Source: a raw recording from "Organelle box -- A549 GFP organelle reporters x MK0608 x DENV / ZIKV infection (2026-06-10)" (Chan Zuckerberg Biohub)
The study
Live A549 human lung adenocarcinoma cells carrying one GFP organelle marker and one mCherry virus reporter are filmed with or without dengue or Zika virus, and with the antiviral MK-0608 (blocks viral genome replication) or its solvent DMSO.

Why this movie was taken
It is one of 16 fields of well C2 (dengue virus plus DMSO) in a collection comparing infection and drug arms; it was not chosen for what it shows. Top left: GFP-TOMM20 (mitochondrial outer membrane), a maximum projection that may not span the whole cell depth. Top right: label-free phase, one plane. Bottom left: mCherry pAL40, a dengue infection sensor; from general knowledge, not the record, such sensors are anchored in the endoplasmic reticulum and enter the nucleus once cut by the viral protease. Bottom right: merge, GFP green, mCherry magenta. Spinning-disk confocal, 0.352 µm per pixel, fixed contrast, gamma 0.7; the brightest parts can saturate. Four frames, 0, 6, 12 and 18 h after the first; virus was added a few hours before filming, dose not given. Cells can move, divide or detach unseen between frames; bleaching, drift and focus are uncorrected.

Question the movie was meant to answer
Do the sensor's distribution, the mitochondrial network and the cells change over 18 h in this dengue-infected, vehicle-treated well, and if so, when and in which cells?

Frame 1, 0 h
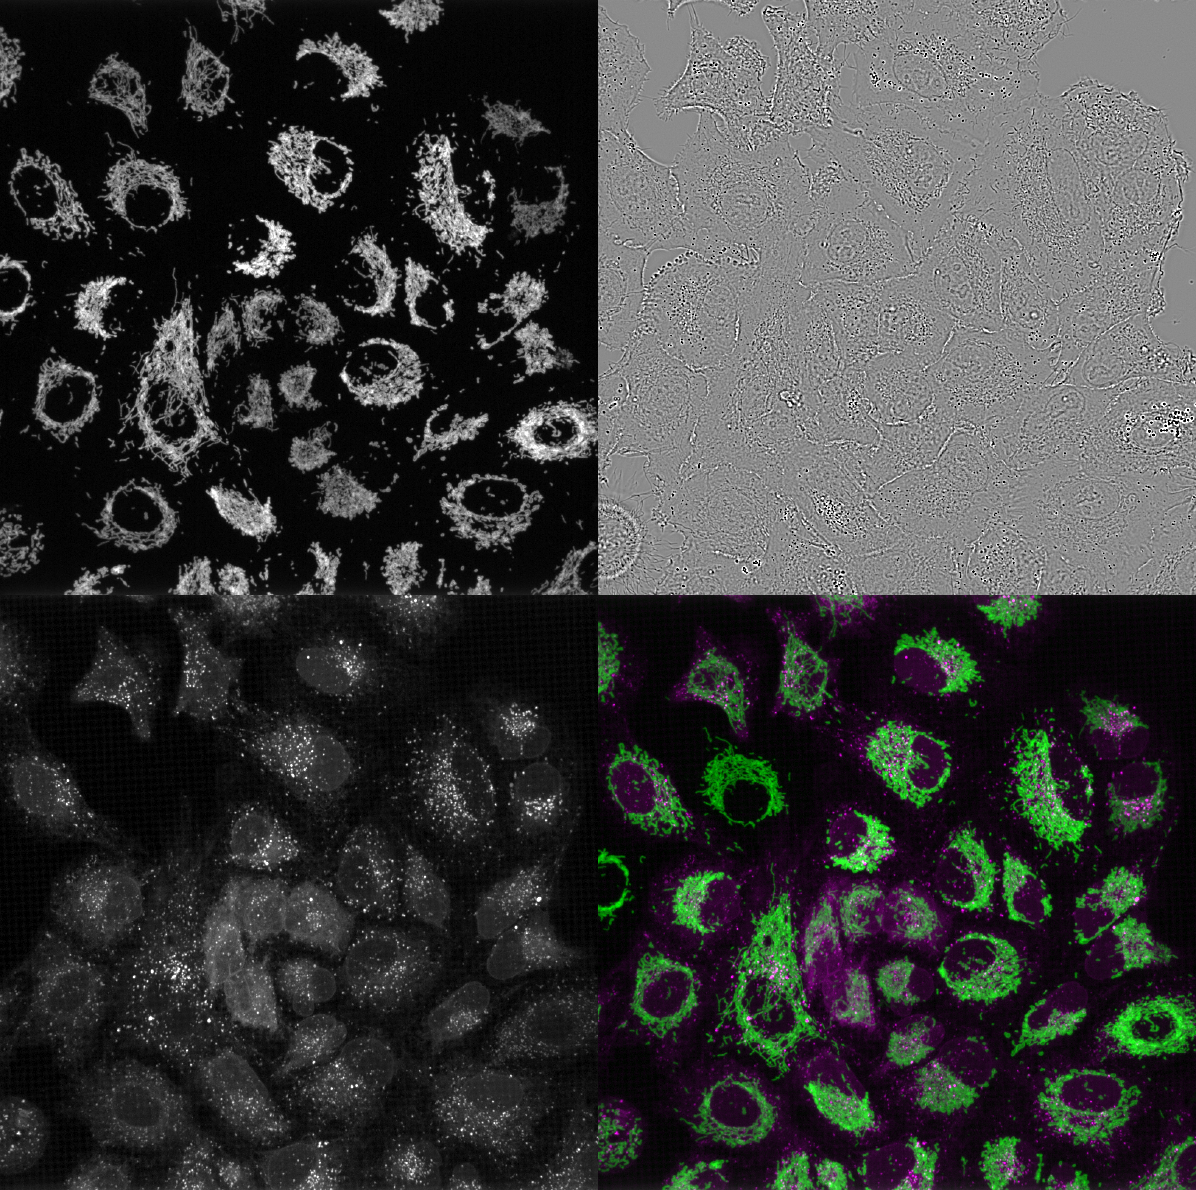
These A549 lung epithelial cells carry two reporters: TOMM20 outlines the mitochondria, and pAL40 is meant to detect dengue protease. Dengue enters by endocytosis, and its RNA is translated at the endoplasmic reticulum (ER), where the viral NS2B-NS3 protease processes the polyprotein and replication compartments form. If pAL40 works like related sensors, cutting it would free mCherry from the ER to enter nuclei; in one such reporter this began about 8 h after dengue infection (PMC9640912). DMSO leaves replication unblocked, so the film asks which cells shift their sensor and whether their mitochondria or survival follow. In other work, dengue has been reported both to elongate and to fragment mitochondria (PMC6288372, PMC4696832).

A few hours after virus addition, the cells form a spread, nearly continuous layer with healthy-looking mitochondria: tubular networks ring the nucleus or gather in a crescent on one side, with short pieces toward the periphery. One rounded cell at the layer's edge may be dividing or detaching. The sensor is mostly a faint haze with juxtanuclear puncta, perhaps lysosomes or aggregates; uninfected wells show the same puncta, so infection is not needed for them. Several nuclei show smooth, weak sensor signal, but at about the level of uninfected nuclei, so this is probably baseline and no clear activation is evident. Expression varies: a central cluster has more diffuse sensor and dimmer TOMM20, while a TOMM20-positive cell, and another cut by the field's border, have almost no sensor and could not report infection.

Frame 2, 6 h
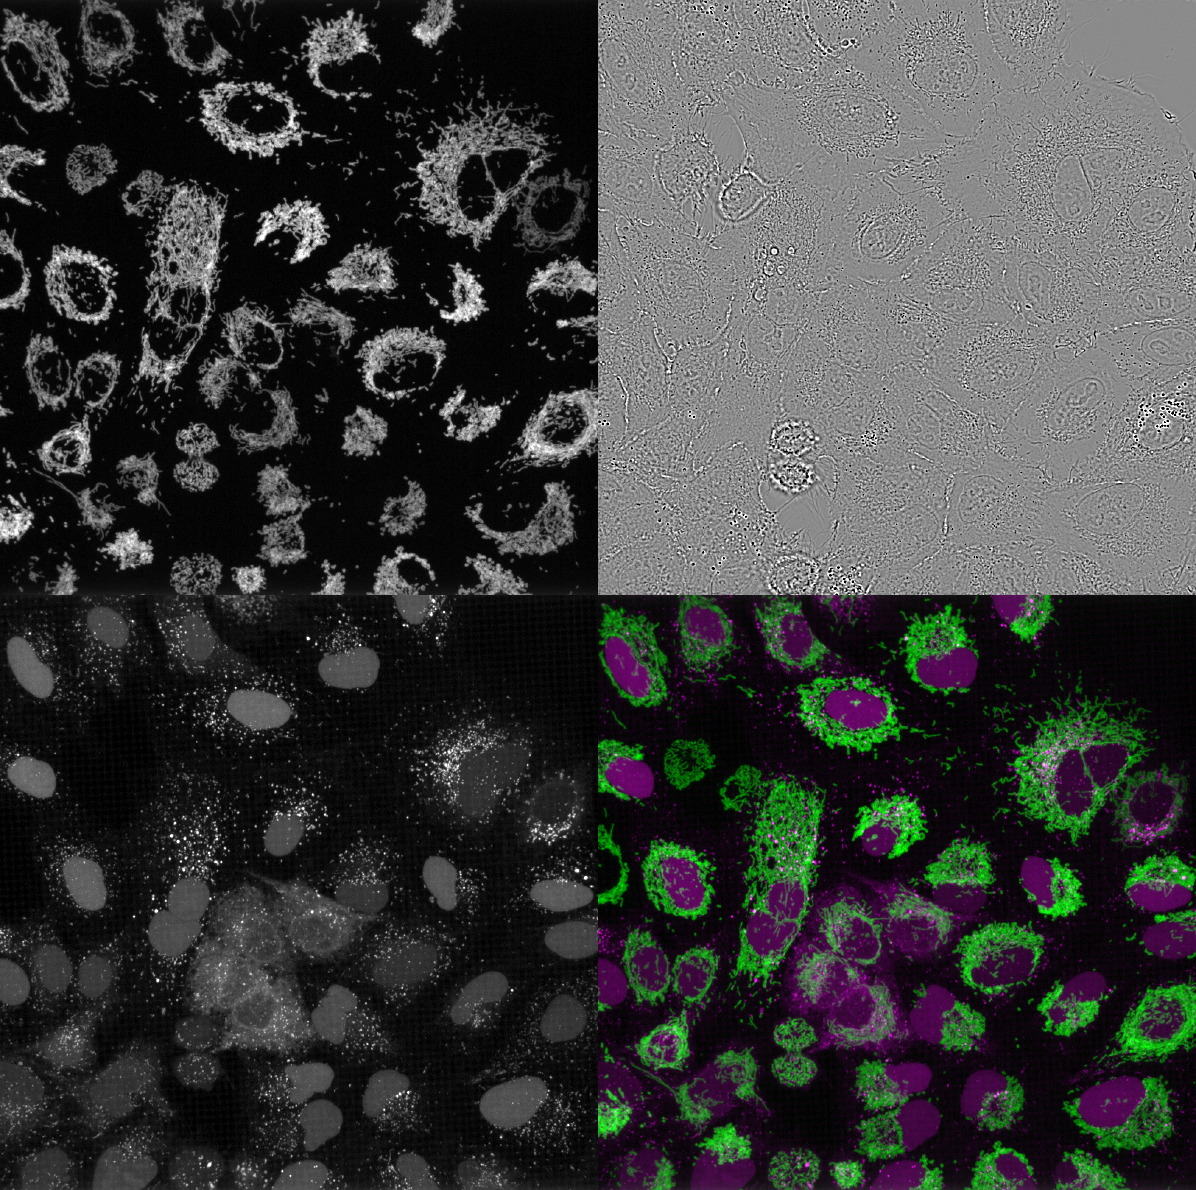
Most cells have now moved their sensor into the nucleus, the change expected if dengue protease is cutting pAL40 and freeing mCherry from the ER. Roughly 28 of about 40 cells have smoothly filled nuclei at least twice as bright as the adjacent cytoplasm, and typical nuclear signal is about 2.5 times its 0 h level. The cytoplasmic haze has thinned meanwhile, so the sensor appears to have relocated rather than simply brightened. Uninfected wells show no such shift, which ties it to virus exposure. Viral translation has therefore probably begun across much of the layer, at some point in this six-hour gap.

The response is uneven. Four cells of the central cluster keep a reticular cytoplasmic sensor with nuclei little brighter than their surroundings; these cells may be uninfected, at an earlier stage, or poor at reporting cleavage.

Mitochondria have not collapsed: nuclear-positive cells retain rings and crescents of tubules, with shorter, thicker pieces in some. Cells are still dividing. One is in cytokinesis, its short mitochondria shared between two rounded daughters joined by a narrow bridge. Where the sensor-poor cell lay, two small, partly rounded, sensor-poor cells now sit side by side, probably its fresh daughters. Another rounded cell with scattered short mitochondria is probably in mitosis. The layer stays largely attached, so sensor activation precedes any widespread cell death.

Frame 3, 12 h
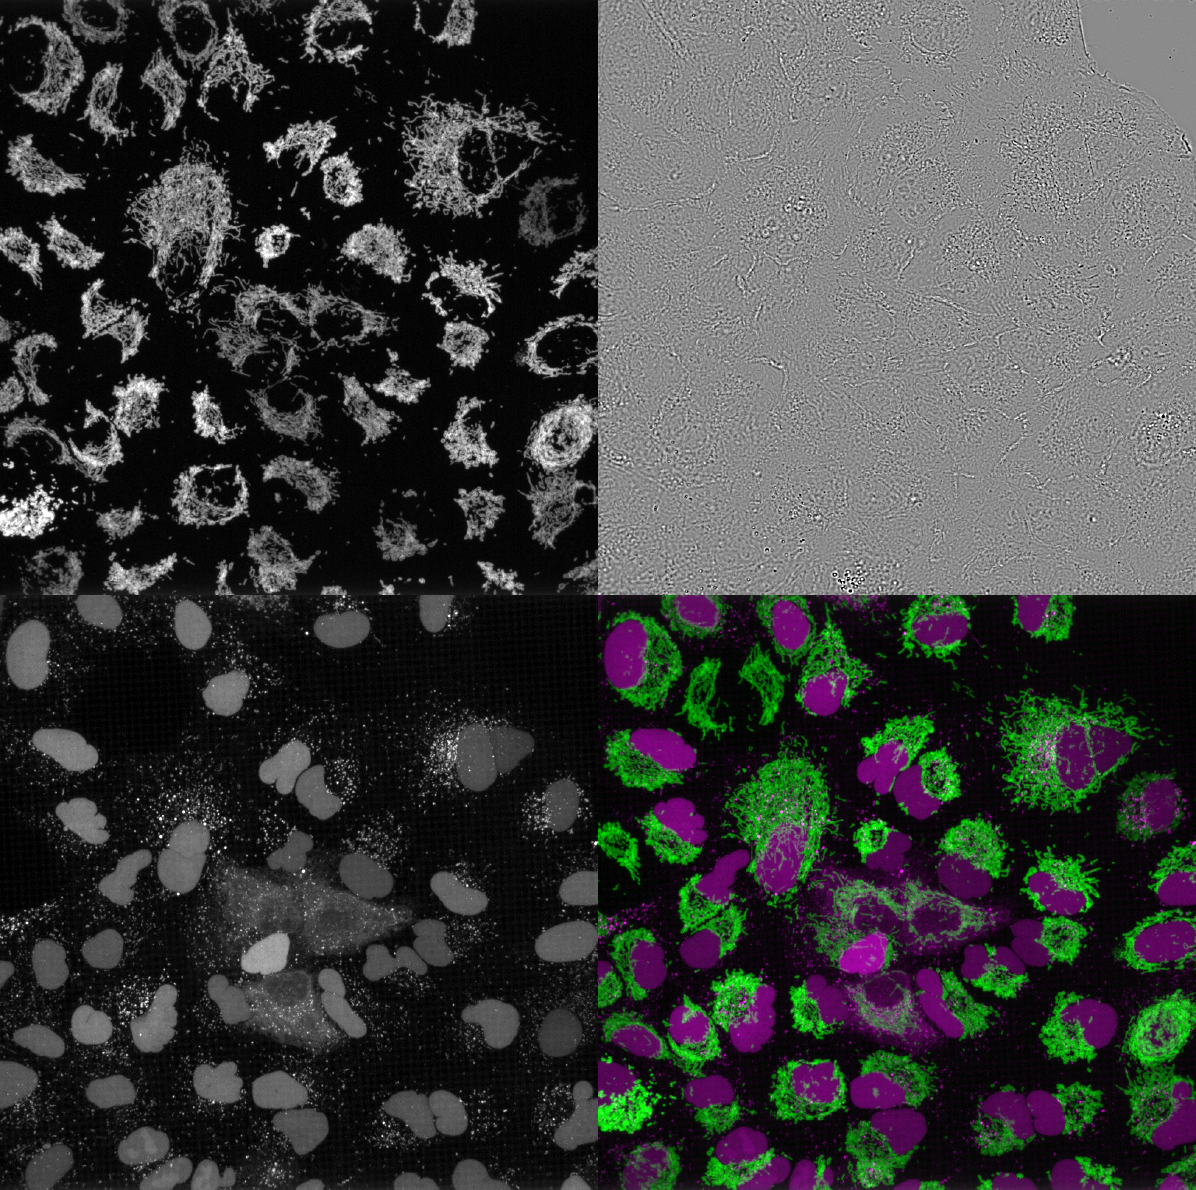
Sensor activation has spread to nearly every reporting cell, and typical nuclear signal has risen by about a third since 6 h, so cleavage is probably continuing in cells that had already responded. The central cluster is partly converting: of the four reticular cells seen at 6 h, three still hold reticular sensor around darker nuclei, and beside them lies the brightest nucleus in the field. That nucleus probably belongs to the fourth, which would weaken the idea that the whole cluster cannot report and favour late or patchy infection.

Many nuclei are kidney-shaped or lobed, often with mitochondria packed beside the indented side. In related flaviviruses, replication vesicles gather on one side of the nucleus in A549 cells, caged by cytoskeleton (PMC13288479), and such a mass might press on it. However, uninfected cells here also have deeply lobed nuclei and one-sided mitochondria, and mCherry filling the nucleus makes its outline easier to see, so infection cannot be named as the cause.

Most mitochondria remain tubular. One cell at the field's edge has very bright, short, swollen-looking pieces, suggesting local stress or strong TOMM20 expression; a similarly bright cell was already near that edge at 6 h. The two sensor-poor daughters have spread into mirrored crescents and still give almost no sensor signal. The layer has closed the gap that lay near them at 0 h and stays flat and attached, without visible widespread death.

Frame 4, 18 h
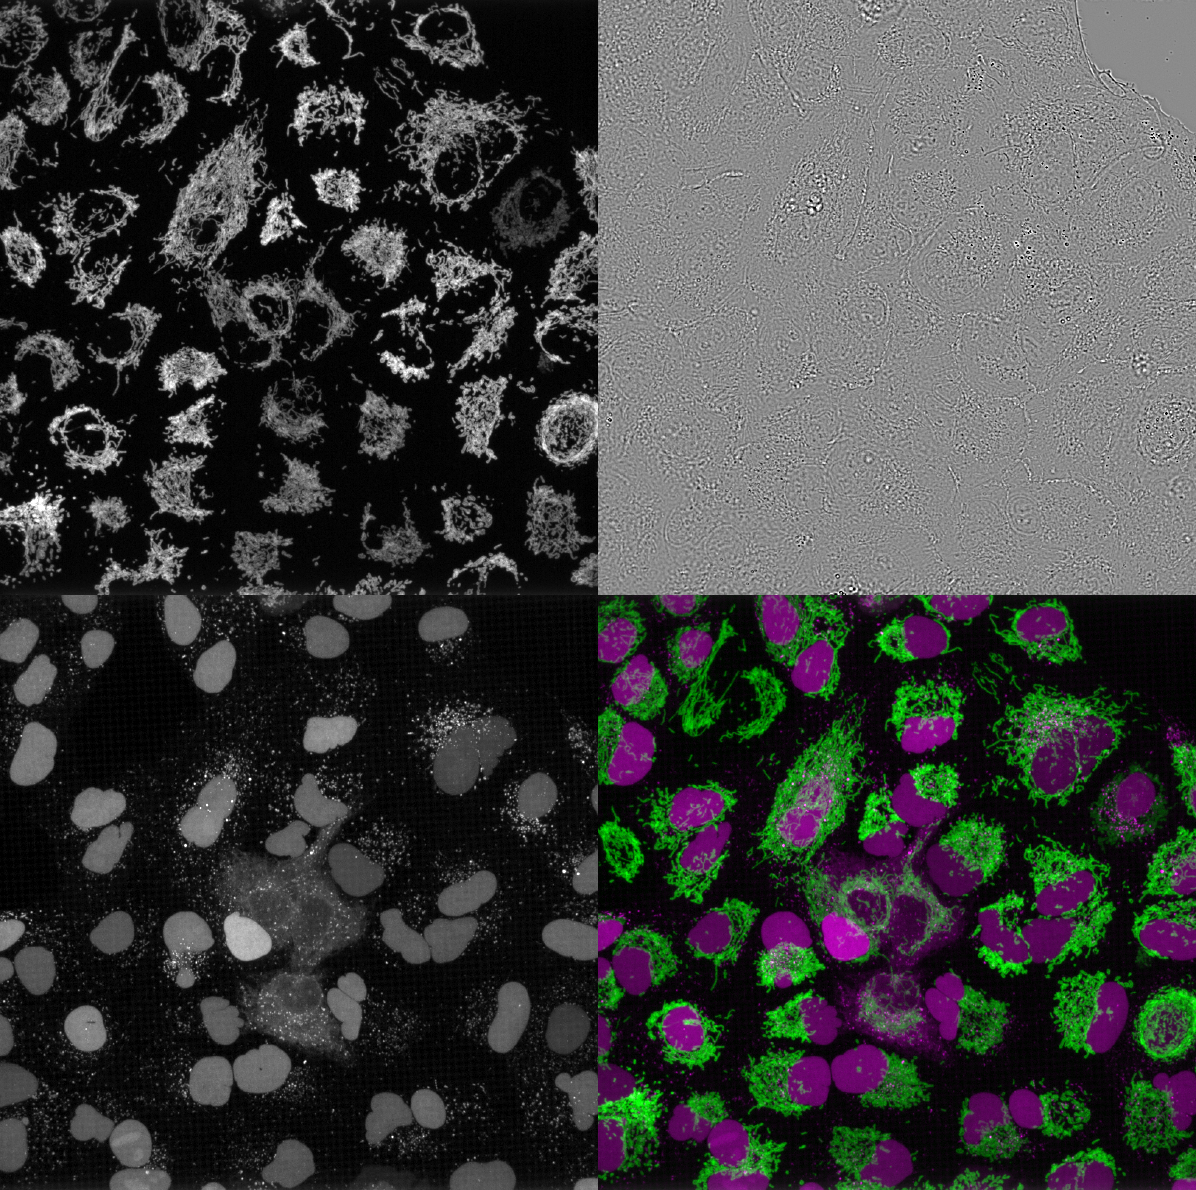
The infection response has reached a plateau: nearly all reporting cells keep mCherry in their nuclei at about the 12 h level, and no further cells clearly convert. The central cluster's bright nucleus persists, while its neighbours still hold reticular sensor around nuclei no brighter than the cytoplasm. Twelve hours after most of the layer responded, they look less like late responders and more like uninfected cells or ones where cleavage is blocked or poorly reported.

Mitochondria remain tubular networks, often capping an indented nucleus, so prolonged sensor activation has not brought general fragmentation or collapse. Several nuclei stay lobed while others look smooth; uninfected cells have lobed nuclei too, so this variety need not follow infection. Bright, short mitochondria still fill a cell at the same edge and have not spread through the layer; cell movement prevents certain follow-up there. The sensor-poor pair still cannot report, though one has stretched its mitochondria into long parallel strands.

Dark granules, possibly lipid droplets, vacuoles or debris, cluster in a few cells as they did at 0 h and do not mark late damage. The layer stays attached, without widespread death by 18 h. Uninfected wells show no nuclear shift through 18 h, so the shift depends on virus. Two fields of a dengue well given MK-0608 have no clear nuclear filling at 6 h and only a few filled nuclei at 12 h, but many at 18 h. Blocking genome replication therefore appears to delay the response without abolishing it.

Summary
Dengue RNA is translated at the ER, where the viral protease processes the polyprotein. If pAL40 works like related sensors, the same protease frees its mCherry to enter the nucleus, so nuclear mCherry reports viral protein activity. At 0 h the A549 cells held the sensor mainly as cytoplasmic haze and puncta, with weak nuclear signal no stronger than in uninfected cells. By 6 h most nuclei had filled and the haze had thinned, while one cell was completing division and a sensor-poor cell had probably just divided. By 12 h nearly every reporting cell had responded, probably including one in the central cluster, whose three neighbours kept reticular sensor around darker nuclei. Many nuclei were lobed with mitochondria packed against them, but uninfected cells show this too. At 18 h the nuclear response had plateaued, and the same cluster still held out. TOMM20-marked mitochondria stayed largely tubular, apart from bright, short, swollen-looking pieces at one edge. The layer filled a gap and stayed attached, so the response did not bring visible widespread death within this window.

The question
The movie answers partly. The sensor's distribution clearly changes: most reporting cells shift between 0 and 6 h, almost all by 12 h, and the pattern holds at 18 h; a few central cells never convert. Mitochondria show no clear change: they stay tubular, and detached pieces are about as numerous at 18 h as at 0 h. Lobed nuclei are conspicuous from 12 h but are not specific to infection, and cells stay attached throughout. Six-hour gaps hide the exact onset, and movement prevents confident tracking of many cells, especially from 0 to 6 h. Comparison wells attribute the sensor shift to virus: two uninfected fields show none through 18 h. In two fields of one MK-0608-treated dengue well it is absent at 6 h, sparse at 12 h and widespread by 18 h, so blocking replication appears to delay it; replicate wells are needed. Viral staining would still be needed to identify infected cells.

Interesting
1. Holdout cells lie together and carry bright reticular sensor and dim TOMM20. They may be a clone that resists entry or replication, or that expresses the sensor poorly suited to cleavage. Another field of this well also keeps a few unconverted cells together. The pattern is clear; its cause is uncertain. Staining for NS3 and double-stranded RNA after filming would separate uninfected from non-reporting cells.

2. Nuclear filling comes late, not never, with MK-0608. Protease made from incoming genomes, or incomplete block of replication, could slowly cut enough sensor. The delay is clear in two fields of one well, the cause a guess. A dose series with viral RNA measured alongside sensor timing would test it. Lobed nuclei, by contrast, also occur in uninfected cells, so any effect of dengue on nuclear shape needs counts across all arms with a nuclear-envelope stain.

3. Sensor puncta persist in cells whose diffuse cytoplasmic signal has cleared, and are equally present without virus. They could be mCherry retained in lysosomes, or aggregates the protease cannot reach. Persistence of the population is clear, but individual puncta cannot be followed. A lysosomal marker and a cleavage-resistant sensor would distinguish these possibilities.

